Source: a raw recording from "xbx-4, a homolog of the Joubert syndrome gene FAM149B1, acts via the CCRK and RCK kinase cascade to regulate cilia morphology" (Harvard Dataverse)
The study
The authors filmed GFP-tagged XBX-4 in sensory cilia of live wild-type and dyf-18 mutant worms (DYF-18 is the worm CCRK kinase), in amphid neurons including AWA (head) and phasmid neurons (tail), to make kymographs and measure particle velocities. All recordings are deposited, both those used for kymographs and those filed as not moving or discarded; which group this one belongs to is not stated here, so particle movement should not be assumed.

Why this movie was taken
It is one of several recordings of phasmid cilia in the tail of dyf-18 mutants. Grey is XBX-4::GFP (488 nm), expressed from the xbx-4 promoter (promoter and tag order inferred from the file name). Dendrites and tissue autofluorescence may also be visible; nothing is labelled. Single plane, 258 frames about 0.301 s apart, 0 to 77.3 s; 512 x 512 px, 0.133 µm per pixel. No stimulus is recorded; age, immobilisation and orientation are unknown. Lightly smoothed, fixed contrast with gamma 0.5 (brightest spots may clip), no bleach correction. Apparently motion-aligned before deposit, so shifting black edges and whole-image jumps or rotations can be artefacts.

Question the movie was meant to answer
Where is XBX-4::GFP in dyf-18 mutant phasmid cilia, and does any of the signal move along them; if so, in which direction and how fast?

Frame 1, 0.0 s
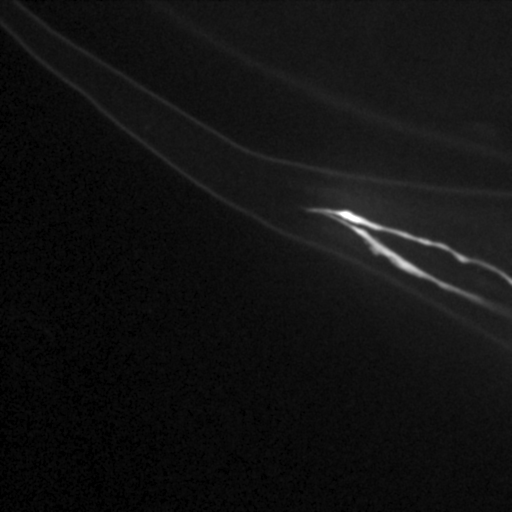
The phasmids are paired tail sense organs. On each side, the PHA and PHB neurons send dendrites back toward the tail tip, and each ends in a cilium inside a channel made by sheath and socket glia. Intraflagellar transport (IFT) motors carry cargo from the ciliary base to the tip and back, typically at about 0.5 to 1.5 µm/s in worm cilia, or one to a few pixels per frame here. The kinase DYF-18 (CCRK) acts with the MAK-type kinase DYF-5 to limit cilium length and regulate IFT and microtubules. The movie asks where XBX-4 sits without DYF-18, and whether it rides this transport.

XBX-4::GFP fills two long neuronal processes, probably PHA and PHB of one side, which converge toward the tapering tail outlined by faint cuticle. The signal is strong and continuous well forward of the convergence, so XBX-4 is probably not confined to cilia and also occupies the dendrites. One process carries its brightest accumulation just before a thin, dimmer tip about 5 µm long. That swelling may be a ciliary base with the cilium beyond it, but without a base marker it could lie within the cilium. The other process is broad and irregular, with a small side bulge. A single frame cannot reveal transport.

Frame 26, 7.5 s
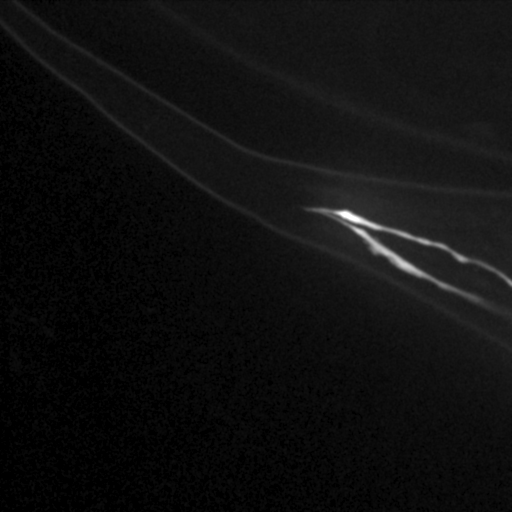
XBX-4::GFP is moving slowly toward the tip inside the presumed phasmid cilia, while most of the protein stays in place. In the thin cilium leading from the broad ending, two successive faint packets advance away from the dendrite at about 0.2 µm/s, each covering over a micrometre in about 7 s. In the cilium beyond the swelling, a similar packet also heads for the tip. This is the direction of kinesin-driven anterograde IFT, so XBX-4 is probably carried by or with IFT trains in this dyf-18 mutant, at well under the typical speed given earlier. Simple diffusion would not keep packets together along straight paths.

The bright swelling, the broad ending and its side bulge keep their places. They are more likely standing pools, either anchored or continually exchanging molecules with no net change, and may feed the trains leaving from the base. The moving packets are only slight brightenings on this stationary protein, so they are easily missed in single frames.

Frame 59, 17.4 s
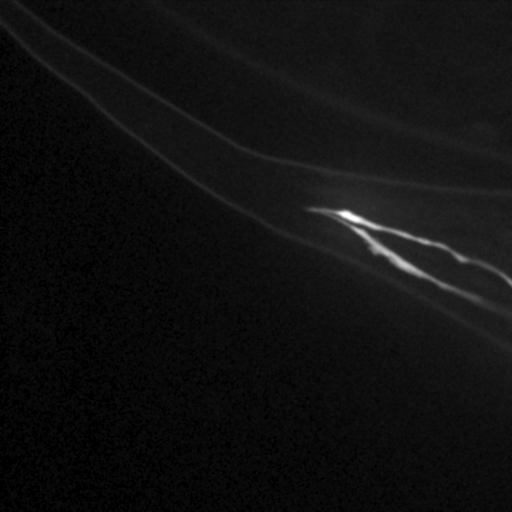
XBX-4::GFP continues its slow outward transport in the phasmid cilia for another 10 s. A new packet leaves the proximal part of the broad neuron's cilium and advances toward the tip at about 0.18 µm/s, and another moves out from beside the swelling at about 0.1 to 0.2 µm/s. At such speeds a packet needs roughly 20 to 30 s to cover 5 µm, so none crosses the whole cilium in this interval. The swelling, the side bulge and the shaft thickenings hold their places, so the bulk of the visible protein remains in standing pools.

The earlier note gave the thin tip to one process, but the broad process also narrows and runs beneath the swelling to merge with it. The tip therefore probably holds both the PHA and PHB cilia, bundled in their shared glial channel and too close to resolve, although overlap in projection could look similar. The broad neuron's cilium would then start farther forward and measure about 7 µm, close to the roughly 8 µm reported for phasmid cilia in other work [PMC11043347]. Neither cilium visibly lengthens or shortens.

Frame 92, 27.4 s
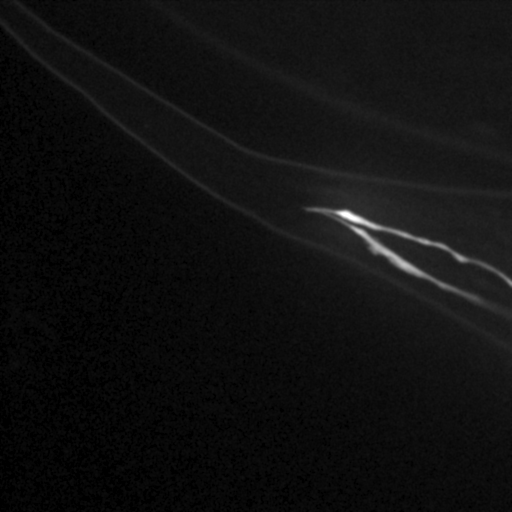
XBX-4::GFP packets are now travelling through the outer half of the presumed cilia. Packets in both cilia advance toward the tip at about 0.2 µm/s and come within about 2 µm of its end, where the two cilia can no longer be told apart. Steady progress over several micrometres fits a motor-driven process better than local flicker or tissue drift, since the swelling and shaft thickenings stay still meanwhile.

Transport is visible in the dendrite too. In the slender process, a faint packet moves toward the ciliary base at about 0.8 µm/s over several micrometres. Dynein commonly carries vesicles in this direction in worm sensory dendrites, so it is probably dendritic delivery, several times faster than the movement in the cilia.

The standing protein remains heaviest in the swelling and fades along the presumed cilia, without a bright cap at their far end. When return transport fails, IFT proteins often pile up distally, and no strong pile-up is present here. The end of the tip shifts by only a pixel or two, too little to indicate ciliary growth.

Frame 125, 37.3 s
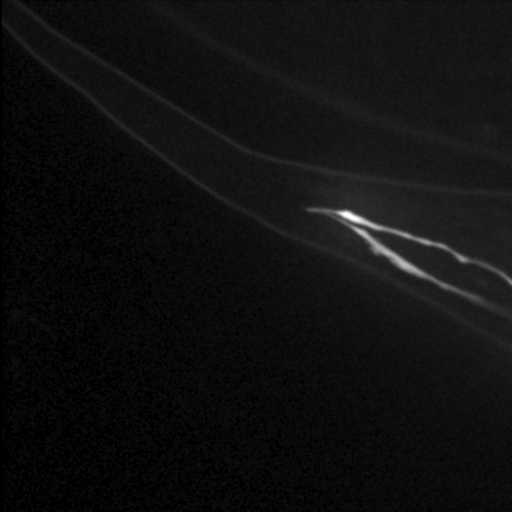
XBX-4::GFP keeps moving outward along the presumed cilia, and the far end of the tip now gains some protein. In the broad neuron's cilium one packet advances at about 0.18 µm/s while another creeps nearer its base at about 0.1 µm/s. The last micrometre or so of the tip becomes about 15% brighter than at the start, although the middle of the cilium has dimmed by about 30% and the broad ending by about 20 to 25%. Packets have been arriving there, so delivery to the tip outpacing removal is a likely cause, though a small focus change could add to it. The tip keeps its length, so this is not ciliary growth.

A packet in the slender dendrite also moves toward the ciliary base at about 0.5 µm/s, while the larger thickenings stay fixed.

The two neurons differ in their standing pools. One concentrates XBX-4 in a compact swelling next to the tip, while the other spreads it along a broad, irregular stretch several micrometres farther forward. This probably reflects the shape of the endings or stable local retention. The two ciliary bases might lie at different levels, but no base marker is present to show it.

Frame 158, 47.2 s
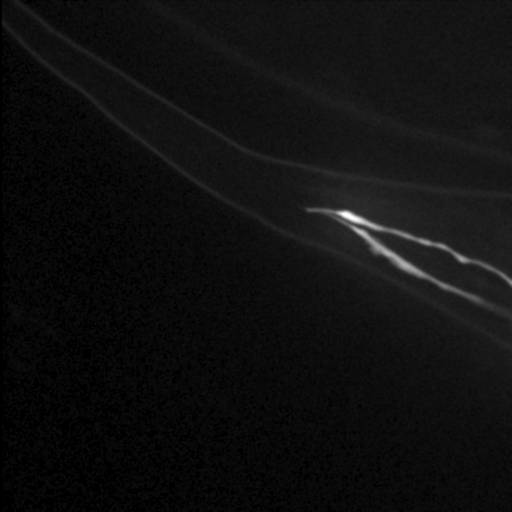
XBX-4::GFP is being carried along the dendrite as well as in the cilia. From about 41 s a faint packet runs down the slender process toward its ciliary base at about 1 µm/s, passing the sharp bend without stopping. This is the usual speed and direction of dynein-driven dendritic delivery, so it probably brings XBX-4, free or on vesicles, to the base. The fixed thickenings along the shafts are therefore not the cargo itself. They are probably local widenings of the neurite or anchored pools, past which small packets move.

Inside the broad neuron's cilium, packets near the base still creep toward the tip at about 0.14 µm/s, several times slower than the dendritic packet. A few fainter traces appear to run back toward the base at roughly 0.4 to 0.9 µm/s. They could be retrograde IFT, but they are weak and one is close to a brief whole-cilium dimming at about 41.5 to 43.5 s, probably a focus change. The swelling and side bulge stay where they were, and the presumed cilia keep their length to within about a pixel.

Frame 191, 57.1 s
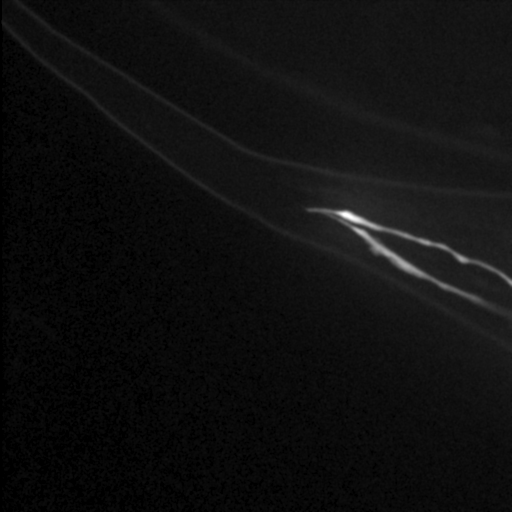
XBX-4::GFP is still delivered to the phasmid ending and still leaves slowly into the cilium. The fast packet in the slender dendrite continues to about 54 s, coming within a few micrometres of the swelling before it is lost against the stationary protein. It has covered more than 10 µm at about 1 µm/s. In the broad neuron's cilium, a fresh packet sets out from the base at about 0.16 µm/s, so outward transport persists. No clear packet stands out in the other cilium during this interval, where the bright swelling could hide one.

The side bulge on the broad ending is stable: it neither lengthens, retracts nor pinches off. In other work, worm ciliated neurons bud vesicles from near the ciliary base into surrounding glia, more so when cargo accumulates there [PMC8492061]. Nothing is seen leaving here, so the bulge is more likely a fixed irregularity of the dendritic ending, or perhaps a slow or stalled outgrowth, than a vesicle being released. Whether loss of DYF-18 causes that shape cannot be judged from this worm alone.

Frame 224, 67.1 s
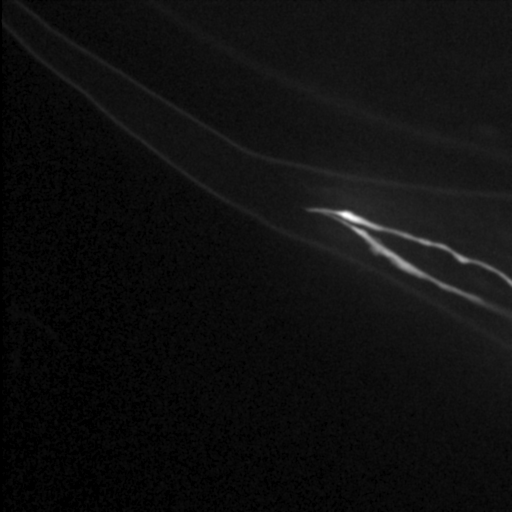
XBX-4::GFP moves outward in a train of packets along the broad neuron's cilium. Several follow one another about a micrometre or so apart, all toward the tip at about 0.2 to 0.25 µm/s, and one is also seen in the other cilium at about 0.2 µm/s. The repeated, evenly directed departures suggest that the base keeps loading XBX-4 onto outgoing transport without DYF-18. A few faint traces seem to head back toward the base at about 0.5 to 0.7 µm/s, but they are too weak to count as established return transport. The swelling, side bulge and shaft thickenings stay in place and dim gradually, as expected from bleaching.

The presumed cilia keep their length to within about 0.2 µm, but this says little about what loss of DYF-18 does to length control. A cilium can hold its length while tubulin is added and lost at its tip in balance, and an imbalance that gradually makes a cilium too long or misshapen could act over many minutes or during development. Over about a minute, growth or shortening slower than a few tenths of a micrometre per minute would be hidden by small tissue shifts, so the steady tip rules out only rapid change.

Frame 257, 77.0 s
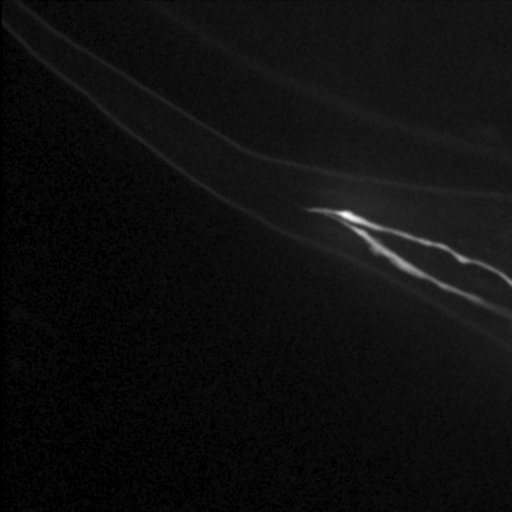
XBX-4::GFP packets are still moving tipward in both presumed cilia as the recording closes. Near the base of the broad neuron's cilium a packet advances at about 0.14 µm/s, while others in the outer third move at about 0.25 to 0.3 µm/s and reach the end of the tip. Pooled over the recording so far, movement quickens from about 0.18 µm/s near the base to about 0.3 µm/s near the tip. In phasmid cilia, slow kinesin-II takes trains through the transition zone and faster OSM-3 then takes over, with speed rising after the first micrometre [PMC11043347]. A similar but much weaker rise here could mean that the handover is delayed or that the motors run slowly, but no motor is labelled. The swelling, the side bulge and the shaft thickenings remain as standing pools, and the tip keeps nearly constant brightness.

The persistent signal and arriving packets support a cautious conclusion. If the tip is the PHA and PHB cilia, DYF-18 is required neither for XBX-4 to enter them nor for its outward transport. The slow speed suggests that DYF-18 instead affects how fast this transport runs.

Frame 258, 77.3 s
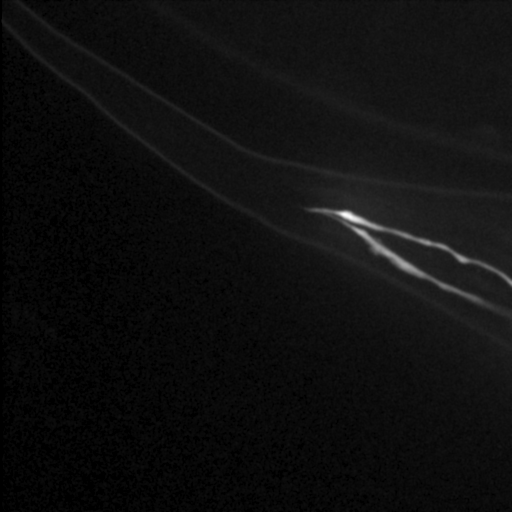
XBX-4::GFP shows no visible change over this last 0.3 s, and none would be expected. At about 0.2 µm/s, the ciliary packets would advance only about 0.06 µm, half a pixel. The swelling, the side bulge and the shaft thickenings stay in place, and the thin tip is as bright as one frame earlier.

Throughout the movie, then, this dyf-18 mutant keeps most visible XBX-4 in stable pools along the dendrites and near the presumed ciliary bases, while a small part moves. Packets travel outward along both presumed cilia at about 0.1 to 0.3 µm/s, and occasional packets reach them along the slender dendrite at about 0.5 to 1 µm/s. Return transport from the tip is only hinted at.

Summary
The phasmid neurons PHA and PHB sense chemicals through cilia at the ends of their dendrites, near the tail tip. IFT motors build and maintain these cilia, and DYF-18 helps regulate their length and transport. In this dyf-18 mutant, XBX-4::GFP fills two converging processes, probably PHA and PHB of one side. From 0.0 s it is strongest in a swelling just before a dim tip about 5 µm long, which probably contains both cilia. The neighbouring ending is broad and irregular, with a side bulge.

Most of the protein forms standing pools that keep their places to 77.3 s, whether anchored or continually exchanging. Against them, faint packets move slowly from base to tip in the presumed cilia, clearest at 0 to 30 s and 47 to 77 s. Occasional packets also run down the slender dendrite toward the cilium, most clearly at 41 to 54 s. The dendrites and broad ending lose about 40 to 50% of their signal, mainly by bleaching. The far end of the tip instead brightens by about 15% at 29 to 36 s and stays bright relative to the rest, which fits arrival of the packets. The cilia show no clear change in length.

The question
The movie answers most of it. XBX-4::GFP lies along the dendrites, heaviest in a swelling that may be a ciliary base, and weaker in the thin tip. Assigning these regions to cilium and base remains probable, because no ciliary marker is present.

Some of the signal does move along the cilia. Its direction is mainly outward, toward the tip, and its speed is about 0.2 µm/s overall in both cilia, rising from about 0.18 µm/s near the base to about 0.3 µm/s near the tip. Traces returning toward the base at roughly 0.4 to 0.9 µm/s are faint and unproven. In the slender dendrite, packets move toward the cilium at about 0.5 to 1 µm/s.

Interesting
First, outward transport is slow. The same measurement gives about 0.2 and 0.4 µm/s in two other dyf-18 recordings, and about 0.55 and 0.8 µm/s in one cilium from each of two wild-type recordings. Loss of DYF-18 therefore probably slows XBX-4 transport. Delayed handover from kinesin-II to OSM-3 or altered microtubules could explain it. Confidence is high for slow outward movement here and moderate for the genotype effect, given few worms. Imaging both kinesins with XBX-4 in more worms of each genotype would test it.

Second, XBX-4 gains slightly at the far end of the tip while the rest dims. Delivery outpacing return is possible, and loss of related kinases in mammals impairs return transport and concentrates IFT proteins at ciliary tips [PMC11412320]. Focus change, uneven bleaching or overlap of the two cilia could contribute. Confidence is moderate for the pattern and low for the mechanism. Bleaching the tip and following recovery, with a membrane marker, would help.

Third, the broad ending and its side bulge persist for 77 s without visibly growing or pinching off. They may be a stable dendritic irregularity, a slow outgrowth or stalled vesicle release. One of the other dyf-18 recordings has a clear side branch near the ciliary base, and neither wild-type recording shows such an obvious one, so a mutant defect is possible. Persistence is fairly certain, cause unknown. Membrane and glial markers imaged in 3D in many worms would help.

